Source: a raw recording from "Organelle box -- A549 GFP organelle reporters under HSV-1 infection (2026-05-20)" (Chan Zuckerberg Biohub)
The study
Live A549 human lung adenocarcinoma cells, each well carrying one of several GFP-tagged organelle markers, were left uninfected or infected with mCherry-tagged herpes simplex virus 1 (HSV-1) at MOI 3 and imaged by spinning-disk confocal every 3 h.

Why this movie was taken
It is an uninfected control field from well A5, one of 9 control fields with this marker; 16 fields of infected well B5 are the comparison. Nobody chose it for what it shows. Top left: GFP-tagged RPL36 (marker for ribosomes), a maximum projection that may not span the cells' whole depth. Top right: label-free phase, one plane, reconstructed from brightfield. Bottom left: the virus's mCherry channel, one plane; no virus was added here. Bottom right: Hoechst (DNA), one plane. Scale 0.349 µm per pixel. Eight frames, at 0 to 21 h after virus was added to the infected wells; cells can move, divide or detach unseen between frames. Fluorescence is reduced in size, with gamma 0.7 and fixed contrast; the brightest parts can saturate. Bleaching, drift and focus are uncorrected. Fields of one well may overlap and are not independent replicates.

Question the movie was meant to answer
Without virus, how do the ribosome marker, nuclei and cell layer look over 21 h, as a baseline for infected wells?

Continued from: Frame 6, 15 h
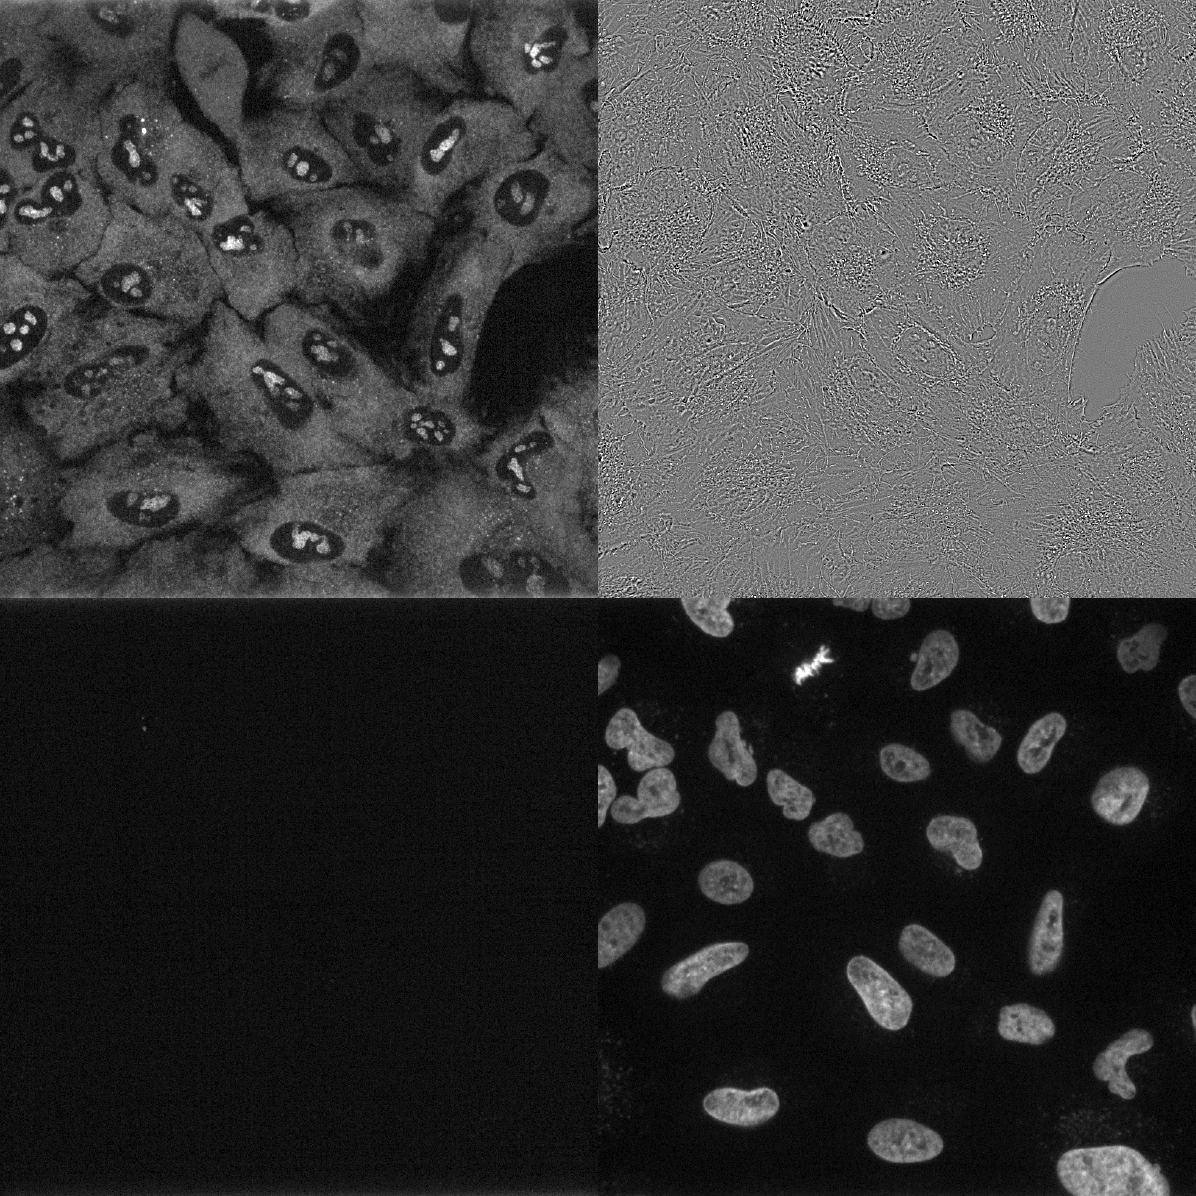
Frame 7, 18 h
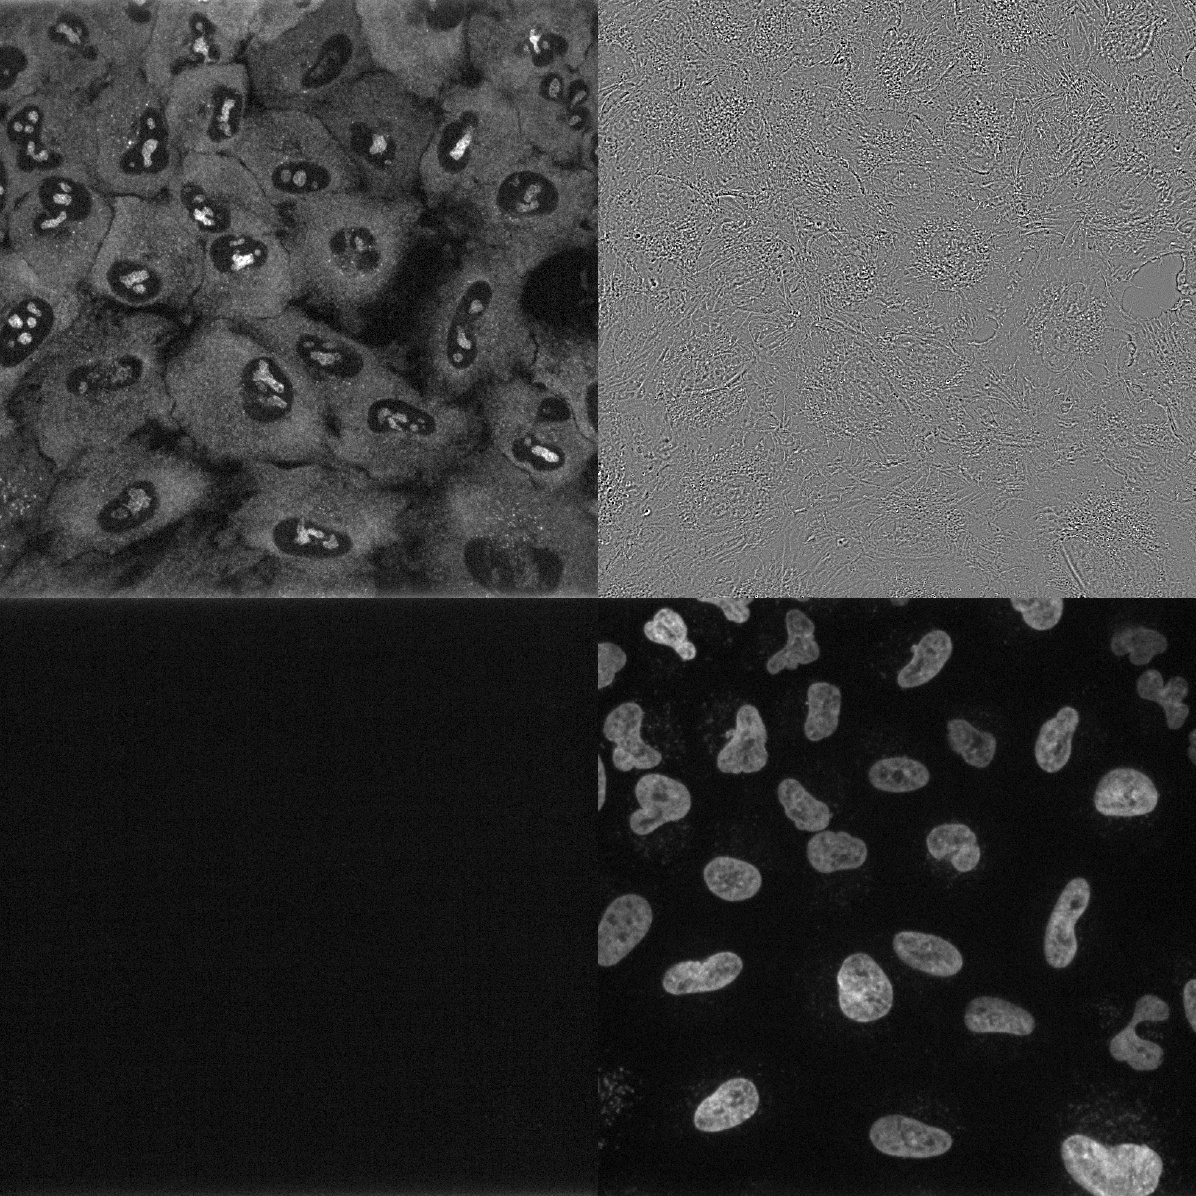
The cell caught in mitosis at 15 h has very probably completed division and returned to ribosome assembly. Its condensed plate is gone, and two modest nuclei lie in its former territory, one oval and one lobed. Both have dark nucleoplasm and RPL36-bright nucleoli, so within 3 h the envelope has probably resealed and rRNA transcription restarted. This strengthens the earlier inferred divisions. The daughters have spread, closing the cleft around the retracted parent. At the top edge, two small Hoechst-bright nuclei have replaced one, perhaps another division, though the field cuts one off.

Gap closure has sped up. The opening is now a small rounded hole, and the left cell, whose border had held, has advanced into it; any tension there did not block movement for long. Its nucleus stays elongated but has bent.

The curved nucleus below the gap has become two lobes joined by a thin bridge, with bright nucleoli mostly in one lobe, so extreme shapes occur without virus. The virus-channel speck has vanished, and the bright GFP-channel granules it marked have gone too. The speck was still strong at 15 h, so the granules more probably left the imaged depth than bleached.

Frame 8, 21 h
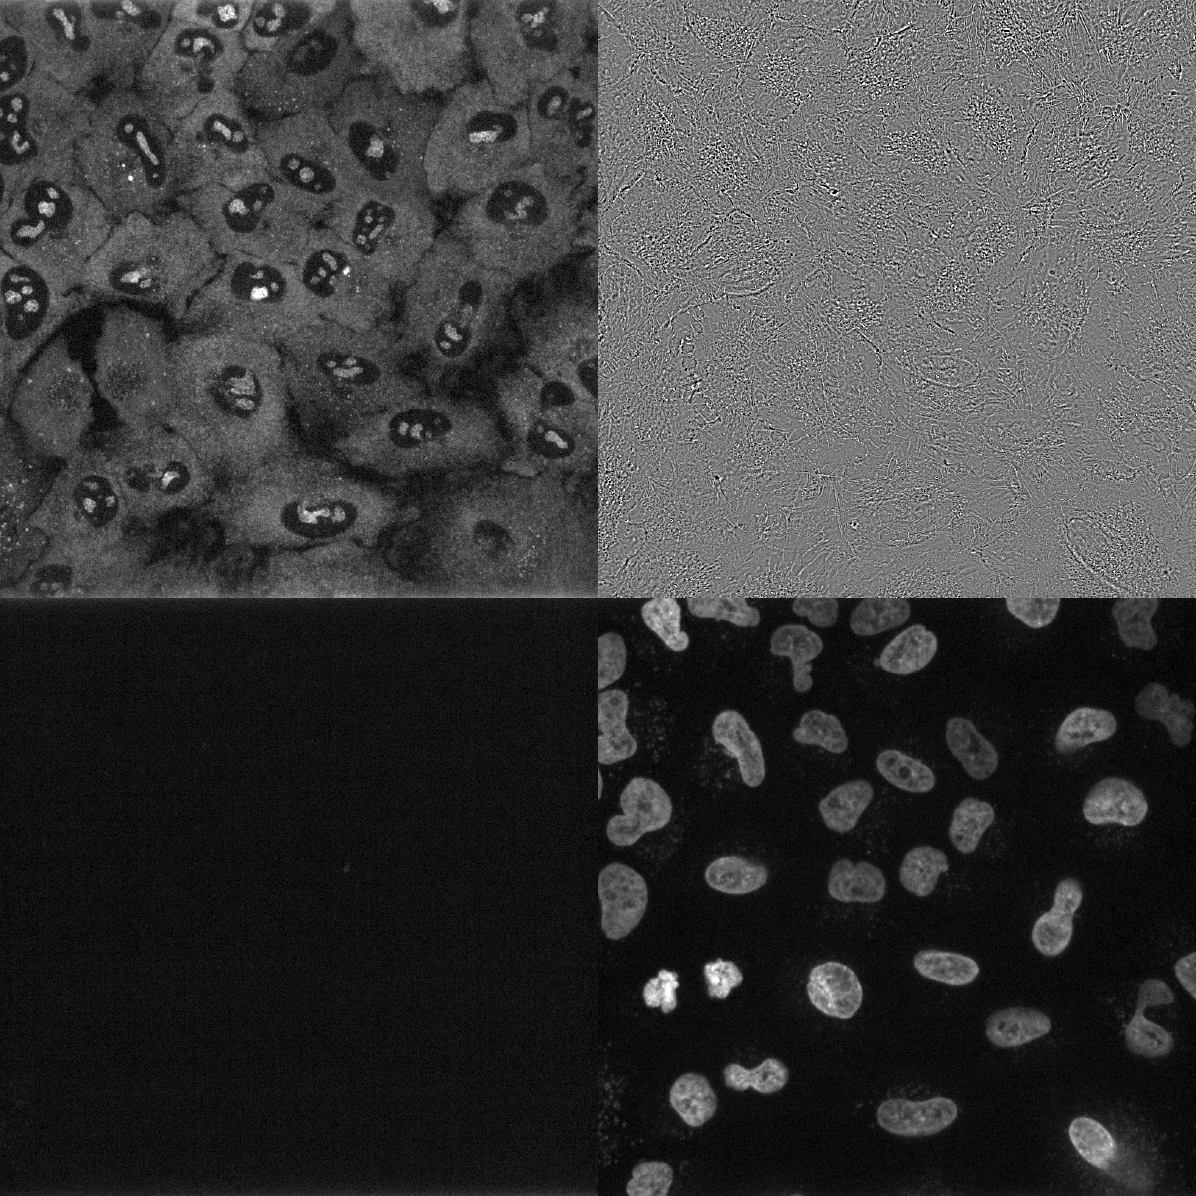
A cell in the left part of the sheet has just divided, and its daughters are caught before nucleolar rebuilding. One elongated nucleus at 18 h has become two compact, ragged, Hoechst-bright chromatin masses in narrow cells separated by a cleft. RPL36 is diffuse across each, with no clear dark nucleoplasm or bright nucleoli, so this is probably telophase, before nuclear import and rRNA transcription have fully resumed. Their retraction has opened temporary spaces in the sheet. Just below, two smaller nuclei replace one, but both already have bright nucleoli, suggesting a slightly earlier division. A third division is likely in the centre of the sheet, where two small nuclei with distinct nucleoli replace one bilobed nucleus whose nucleoli were dim at 18 h.

The gap on the right has closed: phase shows no hole, and thin, RPL36-dim cytoplasm covers it. The elongated nucleus beside it has pinched into an hourglass, so deformation outlasts closure.

A virus-channel speck now lies on a GFP-channel granule beside one of the central nuclei, in a different cell from the earlier speck. In that earlier cell, bright GFP-channel granules are visible again without mCherry signal. Both observations fit autofluorescent granules rather than infection. The uninfected baseline therefore includes division, odd nuclei and transient nucleolar loss.

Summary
These uninfected A549 cells keep RPL36 in nucleoli, where large ribosomal subunits are assembled, and in cytoplasm, where ribosomes translate. Interphase nucleoplasm stays dark, probably because newly made subunits do not accumulate there. The marker shows location, not production rate.

The cells also proliferated and filled open space. Spreading sealed the internal gaps by 3–6 h, and the right-hand gap shrank throughout, from about 5,700 µm² in view at 0 h to 1,000 µm² at 12 h, and closed by 21 h. Visible nuclei rose from about 20 to 35–40. At least nine probable divisions contribute, in every interval except 3–6 h; immigration and possibly field drift add to the count.

Mitosis interrupted the RPL36 pattern. At 15 h a cell with condensed chromosomes held RPL36 almost evenly, and by 18 h two nuclei with nucleoli occupied its place. Probable late-mitotic pairs had speckled RPL36 at 0 h, replaced by nucleoli at 3 h, and mostly diffuse RPL36 at 21 h.

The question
This field answers the question clearly for appearance, but only partly as a baseline. Without virus, interphase cells show RPL36-bright nucleoli, dark nucleoplasm and diffuse cytoplasm at every time, and the sheet becomes more crowded and nearly continuous (0, 6, 12 and 21 h). Nuclei range from oval to bent, lobed or hourglass-shaped. Nucleolar loss accompanies mitosis (15 and 21 h), so alone it should not be scored as infection. I see no spreading mCherry signal and no widespread cell loss; the few mCherry specks lie on GFP-channel granules.

Cytoplasmic RPL36 dims by about a quarter, mostly by 3 h, when the cells spread most; flattening, bleaching and focus could all contribute. Two other control fields of this well also dim, more gradually. One field cannot show well-to-well variation or how infected cells differ.

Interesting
1. Several nuclei at 21 h are dumbbells whose bright nucleoli lie mainly in one lobe. Active rDNA may be confined there, or a constriction may hinder nucleolar movement. The asymmetry is fairly clear, its cause unknown. 3D imaging with rDNA FISH, lamin labelling and nascent-rRNA labelling could test it.

2. RPL36 is even at metaphase (15 h), diffuse in a probable telophase pair (21 h) and speckled in another compact pair (0 h), suggesting stepwise nucleolar rebuilding. The order is inferred from different cells, so I am moderately sure. Imaging every few minutes with fibrillarin, a nuclear-import reporter and rRNA labelling would test whether import precedes transcription.

3. A very large nucleus at the lower edge (9–18 h) covers more than twice the area of most neighbours even where the field cuts it off, perhaps reflecting polyploidy. Its RPL36-positive nucleoli are dim by 18 h; at 21 h a smaller nucleus and hazy Hoechst signal lie nearby. Flattening or overlap could also explain its size, and I cannot link these nuclei confidently. Z-stacks, DNA-content measurement and tracking would help.

